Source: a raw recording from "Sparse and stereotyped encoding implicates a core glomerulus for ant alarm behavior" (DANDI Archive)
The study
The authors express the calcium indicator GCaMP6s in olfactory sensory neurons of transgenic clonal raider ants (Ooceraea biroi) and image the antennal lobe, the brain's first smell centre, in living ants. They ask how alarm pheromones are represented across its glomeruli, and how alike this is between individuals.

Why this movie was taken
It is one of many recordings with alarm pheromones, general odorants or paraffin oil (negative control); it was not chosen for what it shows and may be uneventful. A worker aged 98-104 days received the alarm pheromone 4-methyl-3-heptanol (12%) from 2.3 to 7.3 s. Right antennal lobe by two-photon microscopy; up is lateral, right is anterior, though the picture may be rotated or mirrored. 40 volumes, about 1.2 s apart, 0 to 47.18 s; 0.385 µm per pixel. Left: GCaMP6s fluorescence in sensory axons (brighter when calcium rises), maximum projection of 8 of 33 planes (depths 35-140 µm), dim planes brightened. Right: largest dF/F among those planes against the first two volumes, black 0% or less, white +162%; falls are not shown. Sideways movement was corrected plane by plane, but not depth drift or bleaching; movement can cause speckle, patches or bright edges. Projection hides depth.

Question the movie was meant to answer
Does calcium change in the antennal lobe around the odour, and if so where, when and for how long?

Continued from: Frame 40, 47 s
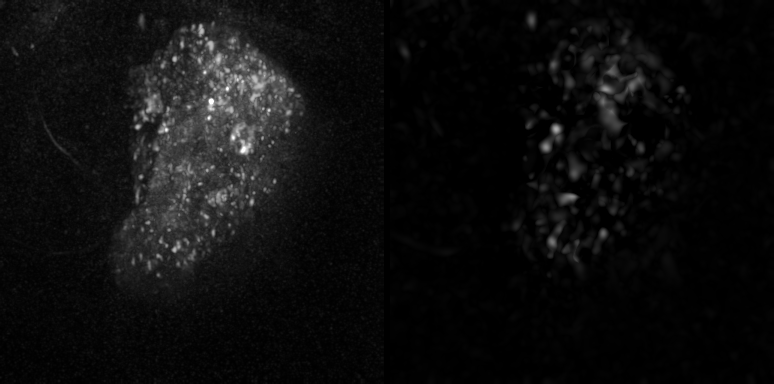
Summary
In ants, odour binding opens receptor-Orco channels in antennal sensory neurons. Spikes reach their terminals in antennal lobe glomeruli, where calcium entry triggers transmitter release. GCaMP6s here reports only this sensory input.

At 0 s the terminals were at rest, with one ring-like structure far brighter than its neighbours. A spot beside the ring brightened from 1 s, before the odour, and halved between 5 and 6 s. Terminals along the dark cleft began to rise in the first volume after 4-methyl-3-heptanol started (2.3 to 7.3 s), dipped at 8 s, then strengthened in the same place and reached the top of the scale by 17 s. They stayed near it until about 36 s, then weakened but persisted to 47 s; a round spot on the same edge rose with them and fell close to baseline. These terminals also flickered on alternate volumes, clearly from 12 to 18 s. Elsewhere, mottling spread from 7 to 8 s, and patches came and went, alternating between volumes from 33 s. Structures outside the lobe changed on many of the same steps, so tissue movement probably caused most of these changes.

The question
This movie answers the question only partly. Fluorescence changes, but a calcium response to the odour is not secure. The spot beside the ring starts too early to be one. The best candidate is the group of terminals along the cleft, with the round spot on the same edge: near black at 0 s, rising from about 2.4 s, strongest somewhere between about 17 and 31 s (the map is clipped there), and reduced at 47 s. A few responding glomeruli would fit other work, in which only a small fraction of about 500 answer alarm pheromones [PMC11265976]. In another 12% recording from this ant, terminals at the same edge also rise by 3.6 s, which gives modest support. Against this, a body outside the lobe rises and falls over a similar span here, so displacement could explain much of it. Nothing shows convincing lobe-wide recruitment, but movement could hide weak responses, and calcium falls are not displayed.

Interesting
1. The ring loses at least a quarter of its brightness by 18 s and about two fifths by 47 s, against about a tenth for the whole lobe. It falls by a similar fraction in this ant's other 12% recording and in one at 0.75%, starting high each time. Depth drift or local bleaching at the start of each recording is therefore likelier than suppression of resting calcium; confidence is moderate. Signed dF/F from depth-aligned volumes, a calcium-insensitive red marker and paraffin oil trials would test this.

2. The cleft terminals begin with the odour but peak well after it and decline slowly. Lingering pheromone, slow receptor deactivation or release from inhibition could prolong firing. Confidence is low, because a bright structure drifting through focus would also rise and fall. Repeated trials with a red reference, odour-concentration monitoring and GABA-receptor block could separate these.

3. The patch between cleft and ring is strong on alternate volumes from 33 to 47 s, and the cleft terminals flicker the same way earlier. I am fairly confident this is movement, but not of its source: muscles, gut or haemolymph pumping could rock the brain. Fast single-plane imaging alongside video of the body, with and without muscle immobilisation, would reveal its true rhythm and cause.

